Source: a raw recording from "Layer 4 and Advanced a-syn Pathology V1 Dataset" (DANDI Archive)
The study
Alpha-synuclein preformed fibrils, which seed Lewy-like aggregates, were injected into mouse primary visual cortex (V1), and neuronal calcium was imaged in vivo 3-6 months later in layer 4, and at 11-13 months in another mouse line.

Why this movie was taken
It is one of many runs collected to follow V1 activity after injection. This is a spontaneous activity run in a live Scnn1a-Cre:GCaMP8s mouse, 3 months after injection; the file does not say whether it received fibrils or was a control. GCaMP8s, mainly in layer 4 excitatory neurons, brightens when they fire; it does not label aggregates. Left: two-photon fluorescence, fixed contrast. Right: the same field as dF/F against each pixel's 30th percentile, black 0% to white +97%; fine speckle is noise and embossed edges are tissue motion. The clip is a 59.6 s excerpt (150 frames, about 0.4 s apart, each averaging 4 raw frames taken at 10 Hz), so faster events are blurred. Frames were rigidly aligned and smoothed. Scale is not recorded; orientation may be rotated or mirrored.

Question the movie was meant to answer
Which cells in this field change in calcium during a spontaneous run, when, and are any changes shared between cells?

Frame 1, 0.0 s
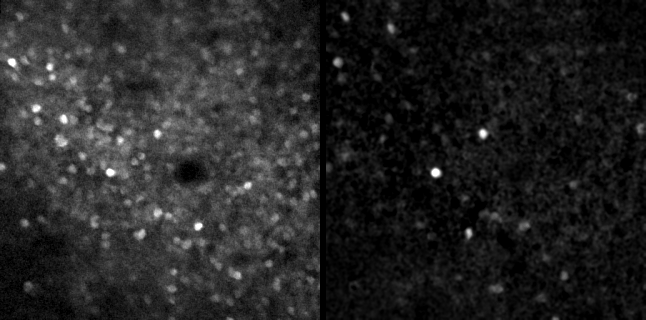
These are mainly layer 4 excitatory neurons in the visual cortex of a living mouse, packed as small cell bodies within a hazy glow that probably comes from their dendrites, axons and out-of-focus neighbours. The unlabelled round gap among them is probably a blood vessel cut across. In V1 generally, layer 4 receives visual input from the thalamus and passes it on through local circuits. Spikes open voltage-gated calcium channels, calcium binds GCaMP8s, and the soma brightens, then dims as calcium is pumped out or buffered. With no stimulus to time the firing, this run tests which neurons become active on their own and whether they do so together. Fibril-seeded synuclein pathology could alter that pattern, but this animal's treatment is unknown and aggregates are unlabelled.

At this moment activity is sparse. Two neurons on the same side of the vessel hold calcium well above their own baselines, probably after recent spike bursts, and a handful of others scattered across the field are more modestly raised. Most cells sit near baseline. Several somata that are bright in raw fluorescence show little dF/F, so their brightness reflects more indicator or steadily higher calcium rather than a current event. One frame cannot show whether the two strong cells share a drive.

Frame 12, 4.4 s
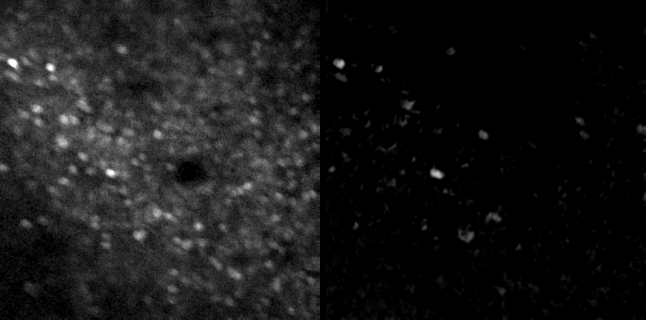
The neurons fire on separate schedules rather than as one population. One cell on the opposite side of the vessel from the strong pair jumps from near baseline by 0.4 s, falls to about half by 2.4-2.8 s and is still raised at 3.6 s. GCaMP8s has a half-decay of about 0.2 s in mouse brain [PMC10060165], so an opening burst was probably followed by sparser spikes, because calcium clearance alone would have ended the signal sooner. The strong pair stays high through 3.6 s, so these cells are probably firing repeatedly too, which refines my earlier reading of a recent burst. A cell below them peaks near 0.4 s, sags, rises a little again by 2.8 s and then declines. From 3.2-3.6 s, a small group by one edge of the field brightens together, and its brightest member is still raised at 4.4 s; shared input is possible, but tissue motion may contribute.

The field-wide drop at 4.4 s is not convincing silencing: somata are smeared or doubled in the same direction, so brain movement probably diluted their signal.

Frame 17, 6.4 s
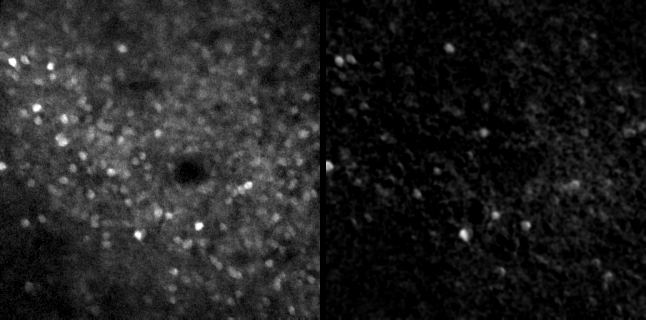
The neurons keep taking turns, and one shows a build-up rather than a single brief burst. Once the somata regain round outlines at 4.8 s, many cells reappear at once, which supports motion rather than silencing at 4.4 s. A neuron beside the cell that was strongest near the vessel jumps by 4.8 s and mostly fades by 5.6 s, while that cell declines too; their staggered timing argues against one simultaneous drive. Below them, another neuron climbs from 4.8 s to a peak near 6.0 s and is only slightly lower at 6.4 s. Calcium that climbs over about 1.2 s probably sums from repeated spikes entering faster than it is cleared.

From 6.0 s, a few cells below and across the vessel brighten while the neuropil on the far side rises diffusely. Shared input reaching dendrites and axons there could do this, but a small focus shift could too, so local synchrony remains tentative.

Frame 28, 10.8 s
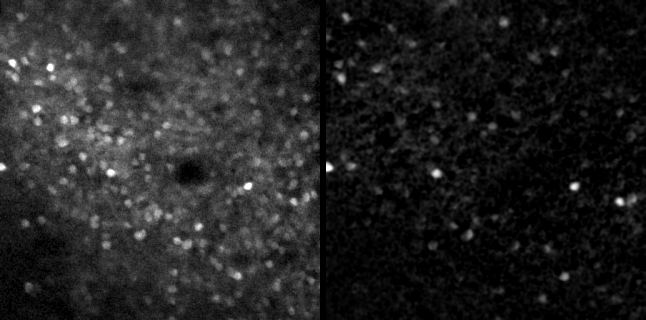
The neurons are now overlapping in activity without firing as one population, because several events last for seconds and so run into one another. On the side of the vessel where neuropil had risen, one neuron goes from faint to strong by 7.2 s and stays high to 9.2 s, easing only slightly by 10.8 s. Such a plateau outlasts the usual GCaMP8s decay, so spiking probably continued. A neuron lower on that side joins by 8.0 s.

Across the vessel, the near-vessel neuron that was strongest at the start fires again: it climbs from 8.0 to 8.8 s and stays raised, while its former partner remains low. The two can therefore be driven apart.

Near the field's edge, two adjacent neurons rise together by 8.0 s, but only one jumps sharply at 9.2 s before falling to a lower plateau. Common input may depolarize both while one fires more, though signal spilling between neighbours could mimic part of this. Several of the group at the opposite edge also brighten together by 9.6-10.0 s. The diffuse neuropil rise on the one side faded without a field-wide event, so these staggered onsets favour small, loosely coordinated groups or independent cells over a shared burst.

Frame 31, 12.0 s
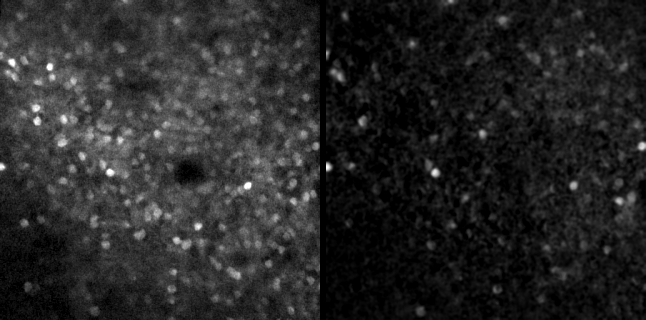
Activity passes to other neurons while older events wind down, with no population burst. A neuron between the vessel and the adjacent edge pair dims steadily from 10.8 to 12.0 s, as expected if spiking slows and calcium clearance catches up. The stronger edge neuron also fades while its partner changes much less, so the gap between them narrows. Those differing courses weaken signal spillover as the whole explanation and suggest that each soma has its own calcium signal.

The neuron above the vessel that belonged to the strong opening pair fires again, brightening at 11.2 s, peaking near 11.6 s and staying raised. Its former partner has stayed strong since 8.8 s and is probably still firing, so the two are active together a second time although they started more than 2 s apart. A close neighbour of that partner rises briefly by 11.6 s, then mostly fades.

At 12.0 s, separate neurons near opposite edges brighten together, though motion may have shifted the one cut by the field's border into view. Neuropil rises across the field at the same moment, most strongly on the edge-pair side, so shared input is possible, but one frame cannot separate it from a change in focus.

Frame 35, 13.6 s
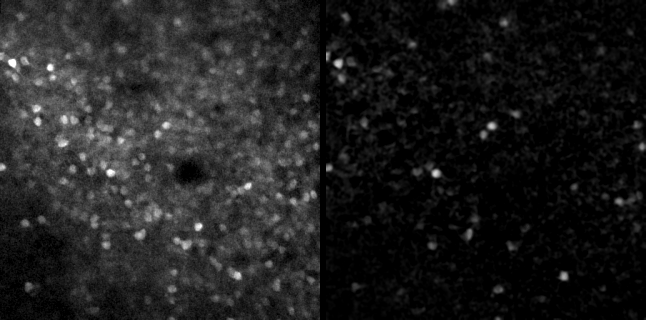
A small cluster above the vessel becomes active with overlapping but unequal time courses, a candidate for local shared activity. The neuron already raised there, one of the opening pair, is joined by two neighbours at 12.8 s. The nearer one keeps climbing to a high level at 13.2-13.6 s, probably from continued spiking, while the farther one eases by then and so does the first. Common input or local excitation could recruit them, but three cells on one occasion could also overlap by chance.

Elsewhere, the neuron low on the far side of the vessel rises again by 12.8 s and holds, and one in the edge group builds to 13.2-13.6 s. The neuron between the vessel and the edge pair keeps dimming, consistent with calcium clearance outpacing entry. The two opposite-edge cells, which rose together, also begin to fall together at 12.8 s, so their timing alone is compatible with a brief shared drive, although motion or chance could produce it. The neuropil rise fades without a population burst.

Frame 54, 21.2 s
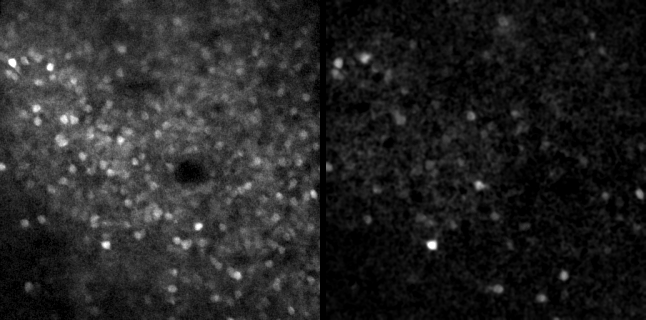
Activity stays local and keeps changing hands. The clearest sharing is in the group at the field's edge: three neighbours are raised together at 14.8 s, two remain strong at 16.0 s as the third fades, and all are lower by 17.6 s. Shared input could start them together while each fires for a different length of time. A different neighbour brightens there from 18.8-20.0 s, so membership shifts.

The cluster above the vessel overlaps rather than passing activity cleanly along. Its strongest member holds until about 15.2 s and then fades, while another neuron closer to the vessel is already strong by 14.8 s and peaks at 16.0 s. That fits loose local recruitment or independent bursts, not a fixed ensemble.

The near-vessel neuron that led at the start stays high to 16.8 s, then falls near baseline by 18.8 s, probably because sustained spiking stopped. Its former partner above the vessel is strongly raised at 18.8 s, so the pair does not always fire together.

Below the vessel, two neighbours peak separately, near 16.0 and 18.8 s. By 20.8 s another neuron there jumps sharply, probably a fresh burst. The faint neuropil rise on the edge-group side could be shared input or a focus shift.

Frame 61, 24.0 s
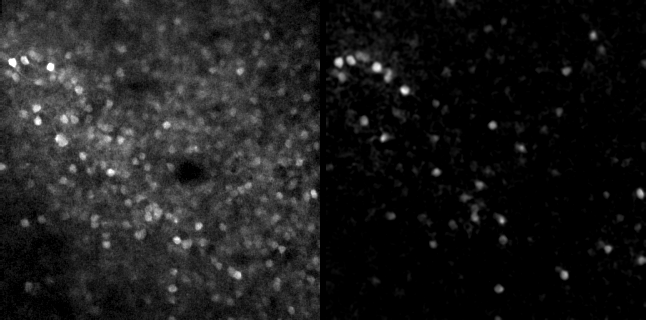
From 23.2 s, many neurons rise together, the broadest shared somatic change so far, but a small focus shift probably explains part of it. About 20 of the 90 most active somata stand well above baseline, against a usual 9, as scattered somata sharpen and neuropil darkens. The two signals do not move together: neuropil first rose across the field, to about 12% above its low level at 22.0 s with the tissue pattern well matched, and its later darkening is mostly that rise ending. A real population burst would normally brighten dendrites and axons as well, so this one remains doubtful.

Within it, an arc of edge-group neighbours is raised together, and the one nearest the tissue's interior keeps climbing to 24.0 s. That uneven growth may be real spiking on top of a shift, so shared local input remains possible.

Clearer individual events came earlier. A neuron just below the edge group goes from baseline at 21.2 s to strong by 21.6-22.0 s, holds, then fades from 23.2 s, probably a burst lasting over a second. The neuron that jumped at 20.8 s declines steadily toward baseline, and one beside the vessel dims after 21.6 s. Both fit spiking that slowed or stopped.

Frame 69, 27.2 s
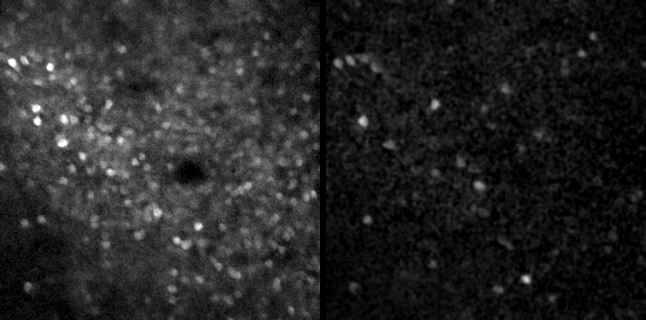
The broad rise subsides and activity returns to separate neurons. Most scattered somata have dimmed by 25.6-26.0 s as the darkened neuropil recovers, which supports a passing focus shift as the main cause of the earlier shared brightening. The edge arc does not fall in step: its innermost neuron fades from 24.4 s to near baseline by 26.0 s, while its neighbours decline more slowly and are still raised at 27.2 s. Different firing durations could explain this, though unequal focus changes may contribute.

Against that return, one neuron beside the vessel stays raised throughout, probably through repeated spiking. Between 26.0 and 26.8 s, a neuron just below the edge group and another between that group and the vessel brighten sharply. A third, farther down, also rises. With neuropil and most neighbours little changed, these are better candidates for real bursts. The first holds at 27.2 s while the second eases, so shared input is possible but chance overlap remains plausible. Across the vessel, a low neuron is raised by 26.0 s and stays so.

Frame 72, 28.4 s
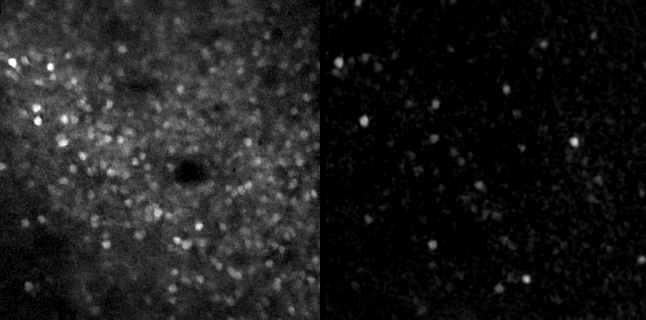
Two widely separated neurons switch on almost together, one across the vessel and one below the edge group's side of the field, the latter firing again after its strong burst near 21 s. Each goes from near baseline at 27.6 s to raised by 28.0 s, the far-side cell much more strongly. By 28.4 s the far-side cell has barely dimmed, whereas the other has lost about a quarter, so their spike bursts probably differ in length. Shared input could start both, but most neighbours do not join, so chance overlap remains plausible.

Neuropil falls across the whole field by about 8 percentage points between 28.0 and 28.4 s. The tissue pattern hardly changes, so a focus shift is not an obvious cause, and the somatic bursts outlast whatever ended the diffuse signal.

A neuron above the vessel builds to 28.0 s and then eases slightly, probably through continued spiking. The edge arc separates further: its outermost member stays strong as the others dim. The neuron just below it also remains active, whereas the long-active cell beside the vessel finally declines, suggesting that its firing has slowed.

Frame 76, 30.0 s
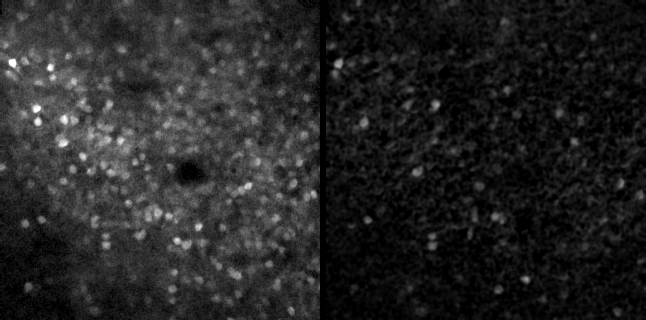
Activity passes between two neighbouring neurons on the edge-group side, while cells that were active earlier wind down. One neuron goes from barely raised at 28.4 s to strong by 28.8-29.2 s and has lost nearly half its signal by 29.6 s, probably a brief burst followed by calcium clearance. Its neighbour, already modestly raised, is strongest at 29.6 s, as the first dims, and stays raised. Local excitation could link them, but one staggered pair cannot exclude independent firing.

The far-side neuron that switched on at 28.0 s declines steadily to about half its peak by 29.6 s and lingers there at 30.0 s. The neuron just below the edge arc steps down by about a quarter at 28.8 s and then stays moderately raised. Both tails outlast GCaMP8s decay, so some spiking probably continues. Closer to the vessel, another soma appears by 29.2 s, dips, then is clearer at 30.0 s. The fine texture spreading across the tissue by then points to motion, so this last rise and the faint new far-side cells remain uncertain. Neuropil also brightens across the field by 30.0 s, but there is no convincing population burst.

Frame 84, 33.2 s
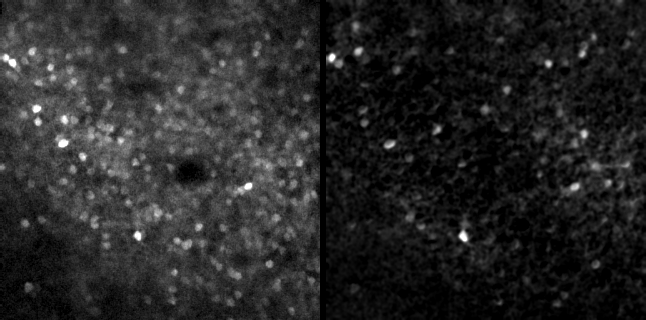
Across the vessel from the edge group, several neurons become active in overlapping turns, a sign of loosely shared activity on that side. A neuron near the far edge is strongest at 30.4 s, a second peaks at 30.8 s, a third is high from 31.2 to 32.0 s, and two smaller neighbours are raised by 31.6-32.0 s. Their onsets step along over about a second, so one simultaneous drive does not fit.

Neuropil brightens across the whole field over the same seconds, to about 13% above its low level at 30.4 s and most strongly on this side at 31.6 s. The tissue pattern stays well matched to 31.2 s, so a focus shift alone is a weaker explanation than usual; common input to dendrites and axons could underlie both signals.

By 32.8 s most of these cells have dimmed while blur and embossed texture spread, so calcium clearance and tissue movement cannot be separated. The set of somata in focus has changed by 33.2 s, which makes the new edge-arc cells and a thin, neurite-like process across the vessel uncertain. Better supported is a neuron below the vessel, which rises at 32.8 s and is very strong at 33.2 s, probably through a new burst. An elongated pair across the vessel builds from 31.6 s, suggesting repeated firing.

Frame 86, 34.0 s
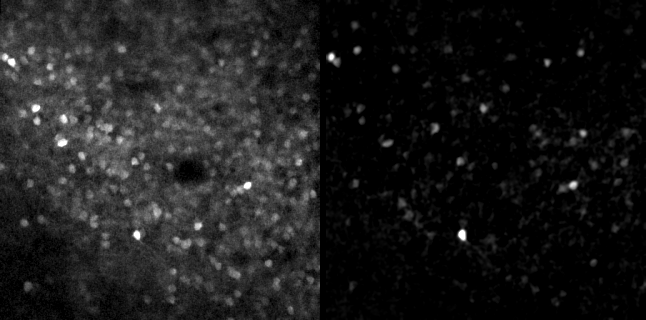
The tissue partly settles and leaves a few neurons with their own lasting calcium signals. As the embossed texture clears and diffuse dF/F falls, many somata dim together, so most of this shared drop is probably recovery from movement rather than coordinated silencing. The neuron below the vessel stays very strong through 34.0 s, which supports a real burst, probably with continued spiking. A faint line leading away from it may be a filled dendrite or axon.

The new outermost edge-arc neuron also holds, but its activity is not yet secure. It lies beside the earlier outermost cell, it jumped together with another new cell in the arc just as the tissue moved, and the tissue pattern there has not returned to that seen before the movement. A change of depth could have revealed both cells without new firing.

The neuron between the edge group and the vessel fades, consistent with clearance overtaking entry. Closer to the vessel, another builds from faint to moderate, and one above the vessel holds as its neighbour weakens; these opposing courses favour separate firing.

Across the vessel, the brighter member of the elongated pair persists. The thin process I noted there breaks into separate soft spots, so it was probably motion smear.

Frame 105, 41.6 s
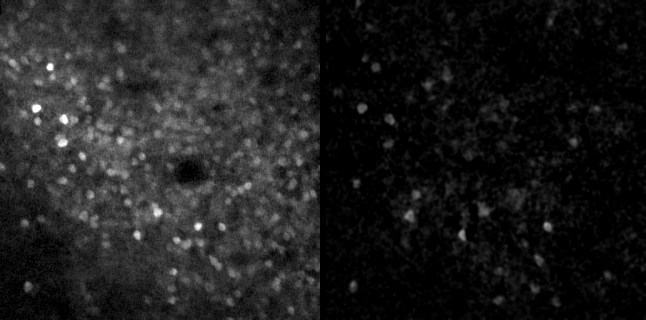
The strong bursts wind down at different rates, then a new set of neurons takes over. The cell below the vessel and the brighter member of the elongated pair stay strong to 35.2 s, then drop clearly by 36.4 s. Both linger weakly afterward, too long for GCaMP8s decay alone, so their firing probably tapered rather than stopping. A faintly raised neuron near the far edge jumps by 35.2 s and subsides over several seconds. The neuron just below the edge arc jumps again at 34.8 s and stays raised to 37.6 s as the outermost arc cell dims. These separate schedules again argue against one drive.

At 38.4-38.8 s, several neurons below the vessel, toward the edge group and near the far edge brighten together, and most are already fading at 39.2 s as far-side neuropil reaches its brightest. Shared input could do this, but the match to the usual tissue pattern dips just then, so a focus shift remains likely for part of it. The apparent silencing at 40.4-40.8 s is motion, since somata stretch into crescents. By 41.6 s one of those lower neurons is near baseline and a neighbour is raised instead, a possible local handoff whose timing the movement hides.

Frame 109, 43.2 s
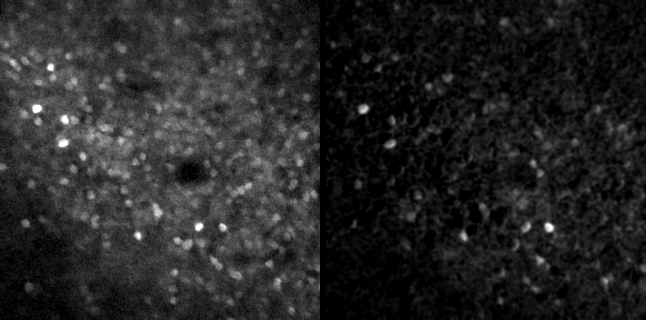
One neuron below the vessel on its far side appears to fire a second time. Its calcium falls from 41.6 s to near baseline at 42.4 s, then is strong by 42.8 s and stronger at 43.2 s, probably because new spikes bring calcium in faster than it is cleared. Its soma stays compact and brightens in raw fluorescence too, which supports a real burst, though focus may deepen the preceding dip. An elongated neighbour rises earlier, at 42.4-42.8 s, and is already easing at 43.2 s, so the two overlap without following one shared time course.

Another low neuron, toward the edge-group side, stays strong through 42.8 s and then drops as an edge-group cell strengthens from 42.8 s. These could be independent bursts ending and starting.

By 43.2 s crescents and embossed texture show tissue movement, so the cell newly visible beside the strongest neuron is probably displacement. The widespread faint rise on the far side is not convincing population activity.

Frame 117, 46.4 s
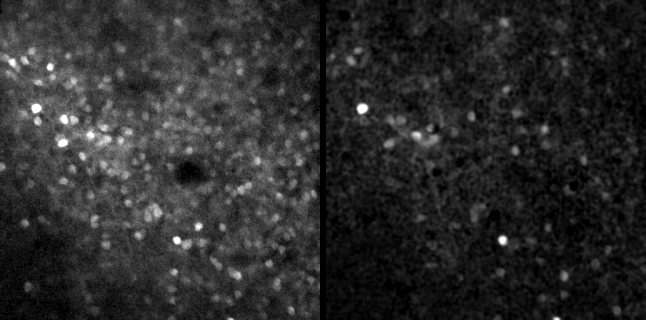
Neuropil brightens across the whole field from 44.8 s and reaches its highest level of the clip at 46.4 s, about 15% above its low level. Focus stays sharp and the tissue pattern stays well matched, so a focus shift is not an obvious cause. In mouse V1 generally, neuropil calcium pools axons and dendrites and is highly coherent over at least 200 µm [PMC5519560], so this could be shared input. The dark vessel lumen brightens by about a tenth too, which leaves stray light or altered illumination possible.

Most somata do not burst with it. Between the edge group and the vessel, one soma jumps by 44.8 s and has lost about a third of its signal by 46.4 s, when an adjacent soma brightens sharply. A third, more diffuse signal beside them rises from 46.0 s. Local excitation or shared input could recruit them in turn, but overlapping independent bursts remain possible.

Two distant neurons build calcium. A strong edge-group cell dips around 44.8 s, then climbs steeply by 45.2-45.6 s, probably through renewed spiking. One below the vessel rises from 44.8 s and is very strong by 45.6 s. Meanwhile the neuron that fired a second time falls sharply by 44.4 s, as expected when a burst ends. The cell that appeared beside it loses its dF/F as the motion texture clears, supporting displacement.

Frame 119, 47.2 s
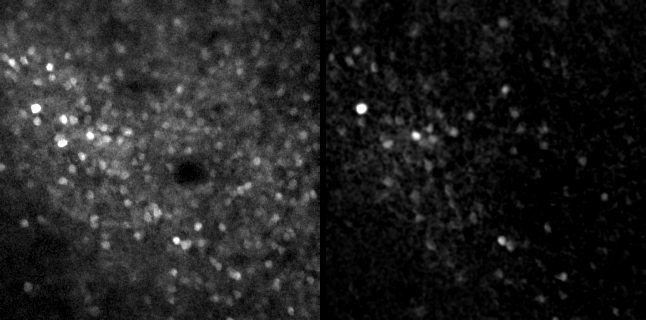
The adjacent trio between the edge group and the vessel resolves into one dominant neuron. The soma that had just brightened is strongest at 46.8 s and only slightly lower at 47.2 s, probably because spiking continues. The diffuse signal beside it fades and leaves a small, weaker soma. Dendrites or axons could have added the haze, but a focus change could also remove it. A neuron slightly nearer the vessel rises modestly by 47.2 s, so local recruitment remains possible but unproven.

The strong edge-group neuron stays near its peak, consistent with sustained firing. The one below the vessel holds to 46.8 s and then drops clearly at 47.2 s, as expected once its spiking slows, while a touching neighbour becomes faintly raised.

The field-wide neuropil rise ends, falling by more than half between 46.4 and 47.2 s. It fades first and furthest across the vessel, as faint somata and texture emerge on the edge-group side. The real end of a shared signal could contribute, but that uneven pattern also fits tissue movement or a focus shift, so it is not evidence of coordinated silencing.

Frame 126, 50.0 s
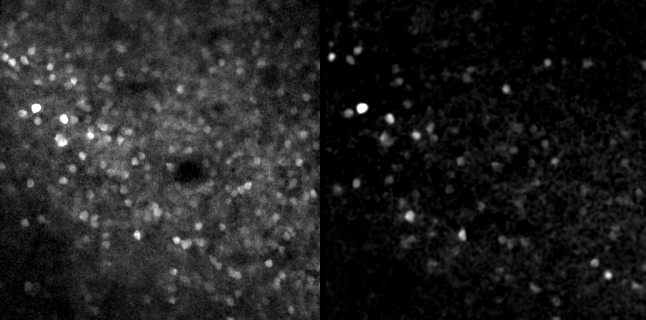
Several neurons become active from 48.8 s, but part of that shared rise is probably a focus shift: neuropil on the edge-group side darkens while somata sharpen, as it did near 23 s. The better-supported events grow unevenly afterward. Two neurons below the edge group, toward the vessel, build from 48.8 s to strong by 49.6 s and hold, and one far across the vessel climbs from faint at 49.2 s to strong by 49.6 s. Spikes probably add calcium faster than it is cleared; shared input to the first two is possible.

Among the former trio, the weaker soma brightens again, roughly matches its dominant neighbour at 48.0 s, then fades while that neighbour persists. Its earlier haze therefore probably included real activity. A neuron nearer the edge is strong by 49.2 s and stays raised, another possible local handoff.

The brightest edge-group neuron stays high throughout, suggesting sustained firing, while the touching pair below the vessel dims, consistent with calcium clearance.

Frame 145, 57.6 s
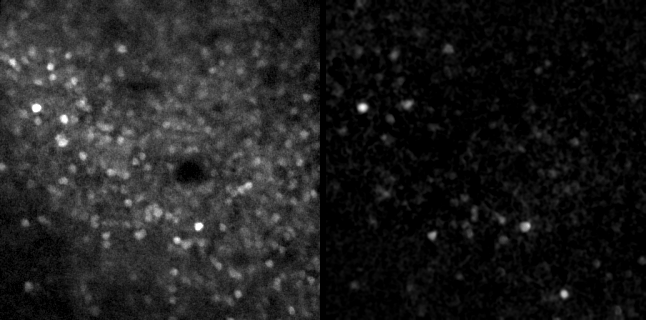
A new set of neurons takes over, some holding activity for seconds. The two cells below the edge group lose most of their calcium by 51.2 s, and a soma between them is raised by 52.4 s, peaks at 53.6-54.0 s, then dims but lingers. This could be a local handoff or independent bursts. Other cells dim at 51.2 s too, some with ring-like outlines, so a focus change probably exaggerates the drop.

Across the vessel, a low neuron bursts by 51.2 s, falls by about half by 52.8 s and fires more strongly again at 53.6 s. Another below the vessel climbs from 52.4 to 54.0 s and holds to 55.2 s. One of the adjacent far-edge pair, strong near 9 s, jumps from baseline at 54.0 s and has faded by 55.2 s, a separate brief burst. A neighbour of the brightest edge-group neuron peaks near 53.6 s and also fades by 55.2 s. Their staggered onsets do not suggest one drive.

Several somata below the vessel appear at 56.4-57.2 s as neuropil darkens. Over the same frames the long-active edge-group neuron, the low far-side neuron and the one below the vessel all sink to a shared low at 57.2 s and begin to recover at 57.6 s. Appearances and dips together again favour a focus shift over a shared burst or slower firing.

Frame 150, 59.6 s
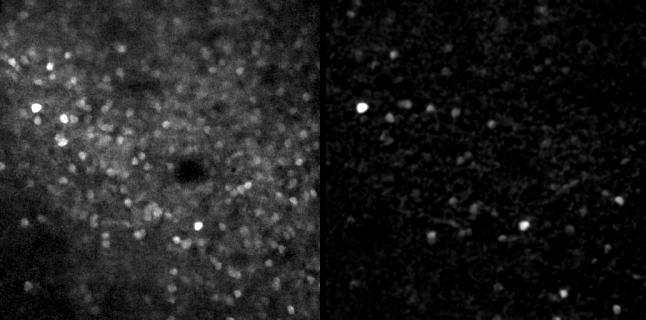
The long-active neurons recover their calcium signals. The edge-group neuron builds from 58.4 s to its highest level of this interval at 59.2-59.6 s, and the neuron below the vessel climbs to 58.8 s and stays high. Both are also leaving the shared dip, so refocusing may add to the rise, but their levels show that firing probably continues. The low neuron across the vessel is raised to 59.2 s and eases only at the end.

Inward from the edge group, one neuron peaks near 58.4 s and fades by 59.6 s, while a neighbour rises from 58.8 s and another strengthens by 59.6 s. This could be local recruitment, or independent bursts that overlap. A still more interior soma appears only at 59.6 s, when streaked texture points to motion, so it is uncertain. Near the far edge, the neuron that burst at 54.0 s fires again at 58.8 s and holds.

The excerpt ends without a convincing population burst. Its better-supported events are cell-specific, with loose local sharing possible but unproven; none of this reveals fibril treatment.

